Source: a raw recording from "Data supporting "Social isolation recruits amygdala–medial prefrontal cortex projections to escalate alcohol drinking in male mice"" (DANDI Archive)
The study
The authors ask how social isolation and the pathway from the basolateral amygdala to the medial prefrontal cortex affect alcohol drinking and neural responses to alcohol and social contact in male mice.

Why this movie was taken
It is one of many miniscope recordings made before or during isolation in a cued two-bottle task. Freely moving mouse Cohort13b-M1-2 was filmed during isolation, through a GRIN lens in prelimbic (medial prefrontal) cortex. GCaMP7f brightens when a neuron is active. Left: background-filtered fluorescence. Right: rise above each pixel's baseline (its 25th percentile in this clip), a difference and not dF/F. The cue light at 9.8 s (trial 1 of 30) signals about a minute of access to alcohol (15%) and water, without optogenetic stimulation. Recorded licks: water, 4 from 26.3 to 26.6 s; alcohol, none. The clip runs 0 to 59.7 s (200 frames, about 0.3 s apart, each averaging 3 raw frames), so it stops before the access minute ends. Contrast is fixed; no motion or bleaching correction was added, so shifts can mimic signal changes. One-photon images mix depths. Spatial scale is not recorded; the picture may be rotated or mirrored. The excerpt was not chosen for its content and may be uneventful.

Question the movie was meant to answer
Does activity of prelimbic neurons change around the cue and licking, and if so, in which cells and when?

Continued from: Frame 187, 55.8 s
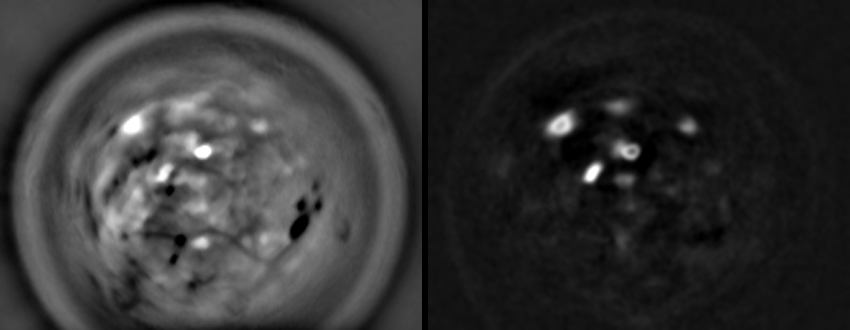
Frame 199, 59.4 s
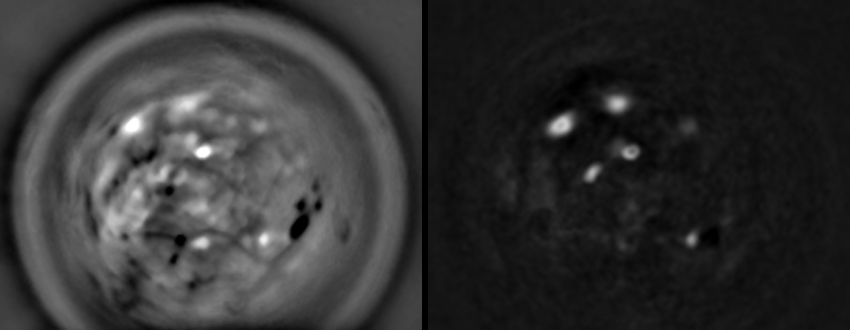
Most of the cells recruited around 54–56 s now wind down, and the oval neuron's fifth episode tapers steadily from about 56.4 s, consistent with clearance outpacing dwindling calcium entry. The brief cell across the field sinks to a faint glow, and the source beside the oval neuron is almost gone by 58.8 s. The large soma looks steady only because its core is clipped: its unsaturated margin peaks near 56.4 s and has lost more than half its rise by 59.4 s, so its firing is waning too. The margin of the neuron that fired at 50.1 s also falls.

Two sources run counter. The farther cell of the gap pair appears at 57.0 s, peaks near 58.2 s and eases, also brightening in the filtered image, while its partner stays at baseline. Streaks along the gap's edge suggest movement adds to this. The elongated source eases from 56.7 s, then brightens again and becomes more compact after 58.5 s, suggesting that it or an overlapping cell resumes firing.

With no licks for over 30 s, this turnover continues without drinking. One trial thus shows changing activity, but cannot establish cue or lick coding.

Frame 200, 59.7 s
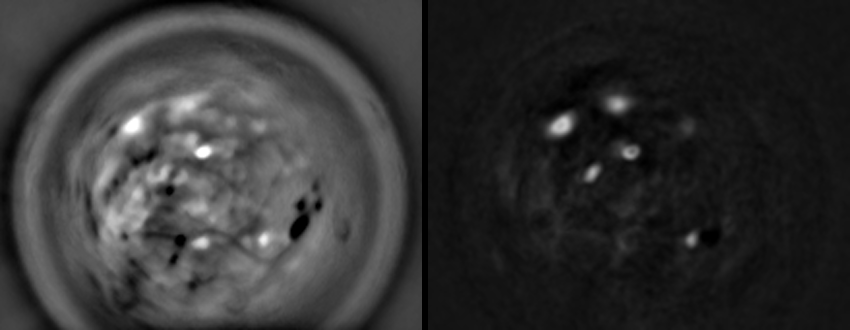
The same few prelimbic neurons remain active as the clip ends, and no new cell clearly joins them in this last 0.3 s. The large soma near the lens edge, the neuron seen firing at 50.1 s and the cell beside the large gap hold almost the same signal. For the gap cell this fits calcium clearing over a longer time than one frame; the other two have clipped cores, which would hide a small change. The diffuse source that had been brightening is now slightly dimmer, so its rise has at least paused, but a single frame cannot show whether its firing has stopped.

Faint line- and ring-like traces that strengthen elsewhere, without a bright soma, probably come from slight tissue movement along vessels rather than from active neurites. Access to the bottles continues beyond this point, so these cells' later course, and any relation to further drinking, remains unknown.

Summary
Prelimbic neurons fire in sparse, shifting sets. Spikes admit calcium, GCaMP7f brightens, and pumps and buffers then clear the calcium, so signals outlast firing. A pair near the lens edge was active before the cue (0–5 s) and had faded to a low level by 17.4 s. After the cue at 9.8 s, a neuron beside the large gap and a central one rose from 10.5–10.8 s; they and a second gap cell rose again within 0.6 s of each other near 13 s. Activity then passed to the oval neuron (about 18 s), a ring-shaped cell (21 s) and the oval neuron again (23 s), all before licking. Around the water licks (26.3–26.6 s), a gap cell and two other sources rose. The oval neuron fired strongly again near 28, 39 and 53 s. Its neighbours followed one after another at 32–34 s, and one neuron, probably also active after the licks, fired intensely at 50.1 s. Several separate cells joined at 54–56 s, and a few remained active at 59.7 s. Mostly staggered onsets, with soma-sized brightening in a nearly still field, favour changing firing over tissue shift for the main events. What drives this turnover is unseen.

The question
The movie answers this partly. Activity does change around both events. After the cue, the farther gap cell rises at 10.5 s and the central neuron at 10.8 s. Around the water licks, the nearer gap cell and a source touching the oval neuron rise from 26.4 s, and another source by 27.0 s. The oval neuron's rise from 27.6 s follows the licks but resembles its lick-free episodes near 18, 23, 39 and 53 s. Steep rises are no more frequent at these moments than elsewhere: one to five begin in every three seconds of the clip, with three at 9–12 s, two at 24–27 s and four at 27–30 s. One cue and one four-lick bout therefore cannot show coding of either. Movement is a serious alternative: in other work, much apparent task activity of mouse medial prefrontal GABAergic neurons reflects movement and cue signals also found in visual cortex (PMC13345635). With no alcohol licks, the movie says nothing about alcohol responses.

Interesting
1. The oval neuron fires in five strong episodes (near 18, 23, 28, 39 and 53 s), at irregular intervals and mostly away from licking. It may follow a recurring behaviour or internal state. The recurrence is clear, but its cause is a guess. Aligning all 30 trials with video of approach, grooming and locomotion would test this.

2. The gap pair peaks together near 14.4 s but otherwise separates: the nearer cell rises alone around 3 s and at licking, and the farther one alone at 10.5, 29.7, 34.8 and 57 s. This could reflect shared input that is only sometimes effective. I am confident they are separate cells, but unsure about shared input, because scattered light could inflate their similarity. Motion-corrected source extraction and session-long correlations would help, followed by two-photon imaging.

3. One process of the neuron bright at 50.1 s is gone by 53.4 s while its other process weakens only partly and the soma's unsaturated margin holds. Faster dendritic clearance could explain the first, with spikes or local input still reaching the second; my confidence is moderate. The soma core is clipped in the filtered image, so a lower-gain recording and two-photon imaging of sparsely labelled cells would be needed to test it.

